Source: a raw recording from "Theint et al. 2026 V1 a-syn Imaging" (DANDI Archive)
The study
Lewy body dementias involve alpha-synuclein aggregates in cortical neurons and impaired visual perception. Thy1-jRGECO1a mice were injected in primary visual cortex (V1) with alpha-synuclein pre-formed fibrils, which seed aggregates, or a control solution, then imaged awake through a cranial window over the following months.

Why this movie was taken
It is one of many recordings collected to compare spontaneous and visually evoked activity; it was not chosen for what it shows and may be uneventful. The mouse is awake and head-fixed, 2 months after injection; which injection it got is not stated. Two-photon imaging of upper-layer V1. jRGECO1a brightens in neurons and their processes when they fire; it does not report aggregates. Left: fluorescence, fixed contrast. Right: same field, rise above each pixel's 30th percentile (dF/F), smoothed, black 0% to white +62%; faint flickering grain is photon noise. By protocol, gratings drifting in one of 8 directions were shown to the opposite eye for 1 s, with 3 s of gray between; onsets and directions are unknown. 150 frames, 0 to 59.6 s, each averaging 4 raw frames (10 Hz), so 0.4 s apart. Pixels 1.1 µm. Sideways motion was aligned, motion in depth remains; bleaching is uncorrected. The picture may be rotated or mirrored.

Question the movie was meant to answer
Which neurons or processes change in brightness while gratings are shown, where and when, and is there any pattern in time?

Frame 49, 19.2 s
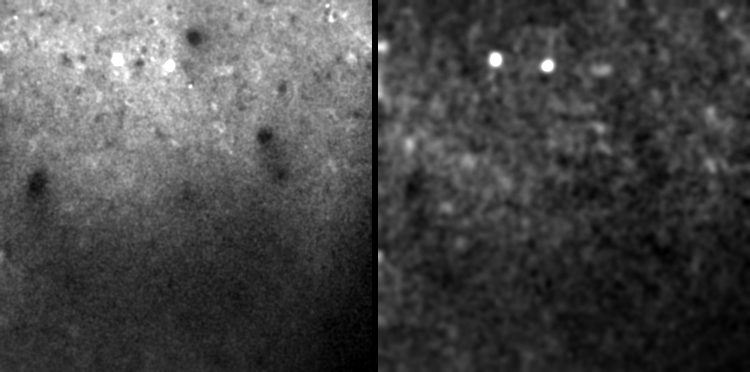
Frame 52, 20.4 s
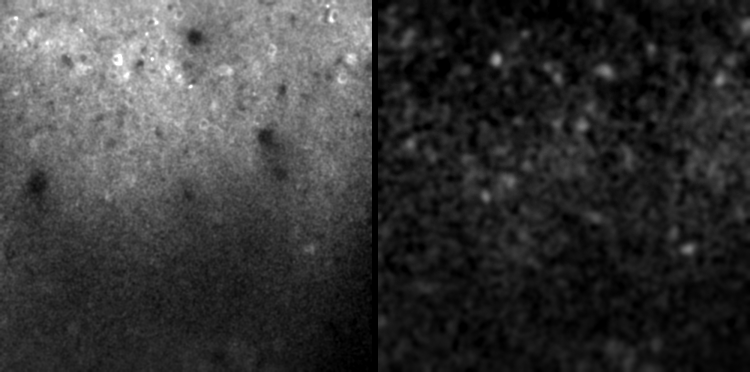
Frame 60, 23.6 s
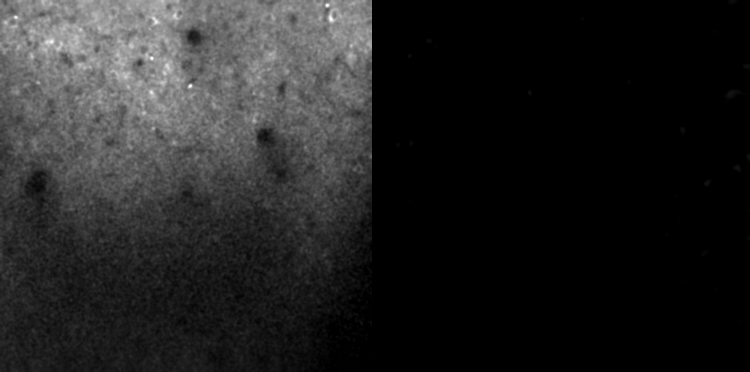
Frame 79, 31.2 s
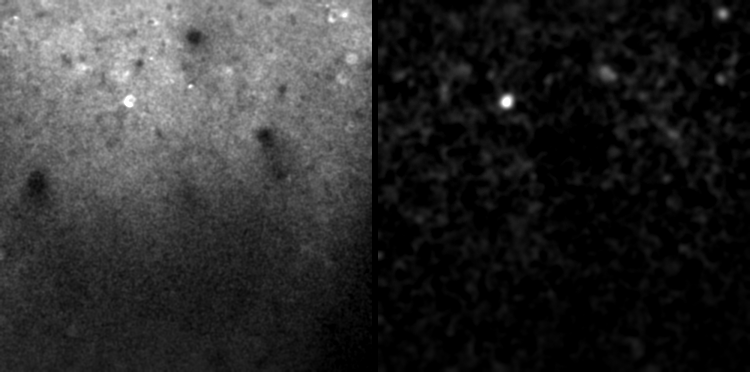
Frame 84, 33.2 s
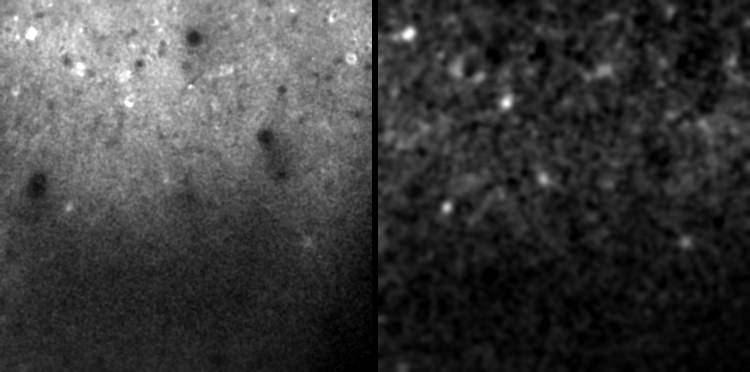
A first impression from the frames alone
A four-cell constellation, including a distant edge neuron, appears to recur, and its third-cell version repeats 8.0 s apart. Seen: at 39.6 and 47.6 s the same arrangement appears while neuropil is below rest: a very bright third cell, its ring-shaped neighbour weaker, a faint signal at the other pair member, and a raised spot at the edge neuron's position, weak at 39.6 s and strong at 47.6 s. The edge position is also weakly raised with the ring-shaped cell at 20.4 s and with both pair members at 41.2 s. The notes treat the edge neuron as unrelated. Inference: the group may be a distributed ensemble with shared input or tuning, and 8.0 s equals two stimulus cycles, so a repeated grating could recruit it. The weak signals may be noise, and the edge neuron also fires without the others at 55.2 s.

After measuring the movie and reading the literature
A distant neuron often fires with a pair
In one minute from a mouse shown moving stripes, a neuron about 150 µm away lit up with one of a bright pair in 5 of its 7 flashes, but all four noted neurons fired clearly together only twice, and the 8-second repeat is probably not the same stripes returning, because the stripe sequence seems to repeat every 32 seconds.

Tests that could not be run come first: no stimulus log, no behaviour and no stimulation of one cell exist here, so any cause is untested. Tests that came out against the four-cell ensemble: C and D coincide no more than locally shifted traces (17 against 17.4 frames), and the dark recording of the same field has no four-cell event.

The first reader saw a bright pair (A, B), a close neighbour (C) and a distant edge cell (D) light up together at 39.6 and 47.6 s. Most of this is in the pixels. D is clearly raised at 20.4, 39.6, 41.2 and 47.6 s, 5.5 to 11.6 times its noise and soma-shaped. B, however, is at noise level at 39.6 s. Across D's seven onsets, A joins in five, B in three, C in three, and all together in two.

D is not unrelated to the pair. A, B and D correlate (0.62, 0.42, 0.34), also after removing population, neuropil, phase and slow drift. C's membership is doubtful: its links fall to 0.08 and below after high-pass. Against that, joint frames of all four exceed every null, and A+C+D at a higher threshold exceeds shifts (11 against 1.7). The cells were picked from 157 and no p value corrects for it. Equally strong distant pairs number 95 here and 153 in the dark.

In the dark, A and B still correlate, B and D marginally, A and D not. With so few events this is weak evidence of absence.

Gratings drive cells here: 10 of 37 lock to 4.0 s, against 1 of 32 in the dark. Population patterns recur best at 32 s in four of five grating movies, as expected if eight directions run in fixed order. The main movie is the weak one (0.09 at 32 s, 0.104 at 27.6 s, 0.012 at 8 s). So 8 s apart is probably a different direction, by inference mainly from the other movies. Against this, the rest of the field is also rather alike at the two times (98th percentile).

The processing limits this. Each frame averages 0.4 s, so order within 0.4 s is unknown and coincidences are coarse. Only 60 of 150 s were seen, in one plane. Display clipping can lower bright peaks but not create them. Alignment residue and focus do not explain the events; slow depth motion is not fully excluded.

The best account is ordinary loose co-activity, as described for mouse V1 in PMC8376248; only this set of cells is new. The source paper could not be opened, and the injection is unknown, so nothing here bears on synuclein.

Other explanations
1. The same grating 8 s apart recruits the group: about 0.05. Test needed: stimulus log; not available. Substitute: lag at which population patterns recur (no significance test). 32.0 s is the top lag in 4 of 5 grating movies (0.31, 0.25, 0.17, and 0.07, barely above 39.6 s at 0.072). In the main movie 27.6 s is top (0.104), 32.0 s gives 0.09, and the eight-trial average over all phases is -0.009. At 8 s: 0.002-0.012, except 0.109 in the 5-month movie. D has no event at 7.2 or 15.2 s, 32 s before the two events. Events start at 3.2 s of the cycle; 8 of 10 locked cells prefer 1.6-2.3 s. For: without the four cells the two patterns still correlate 0.31 (98th percentile of all window pairs, 96th of same-phase pairs), and the preceding grating windows 0.33 (99th; 98th); with the trial mean removed they rank 4th of 91 and 14th of 105.
2. A stable wired four-cell ensemble: about 0.1. Against: all four clear in only 2 of 7 D onsets, no joint spontaneous frame, CD and AC negative there. For: the excess joint frames. Test needed: longer recordings or stimulation of one member; not available.
3. Arousal, running, or late/OFF drive on A-B-D: about 0.25. For: 6 of 7 D onsets at 2.8-3.6 s; A and D at 19.2-19.6 and 51.6 s are 32 s apart; BD in the dark vanishes with the population. Against: Rayleigh p 0.058 for D, none for A (0.59) or B (0.82); population correlation only -0.09 to 0.16 here. No behaviour trace.
4. Leak, focus or noise: about 0.05 for A, C, D; true for B at 39.6 s.

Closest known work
Nearest: PMC8376248 (opened, passages read): two-photon imaging of layer 2/3 in awake mouse visual cortex; co-active ensembles in spontaneous and grating-evoked activity, links tested by circular shifts, some ensembles confined to one session. Same: co-active cells above shift nulls. Differs: GCaMP6, 5-min sessions over days, no synuclein study. Left as new: only this particular set of cells.
PMC11015011 (opened, passages read): ensembles tied to grating orientation and spatially heterogeneous; stimulus times known there.
PMC4040453 (opened, passages read): V1 noise correlations fall with distance, tuning similarity does not; no named groups.
PMC8643497 (opened, passages read): striatal synuclein fibrils raise whisking-related pair correlations in S1; this mouse's injection is unknown.

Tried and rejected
First traces misplaced A, B and C because saturated pixels fooled the recentring; replaced by a check. Summed onsets at 4 s were not distinctive in the main movie; per-cell locking was (10 of 37 cells at 4.0 s, none at six other periods, 1 of 32 in the spontaneous movie, jitter null 0.5). Phase correlation failed to register the spontaneous movie; template matching worked. One script returned nothing and was rerun. Grating phase could not be carried between recordings. A first pattern comparison that kept the four cells gave 0.47 for 39.2 against 47.2 s, but 0.53 for 7.2 against 31.2 s. Not run: a local-shift null for A+C+D, and a significance test of the 32-s lag.

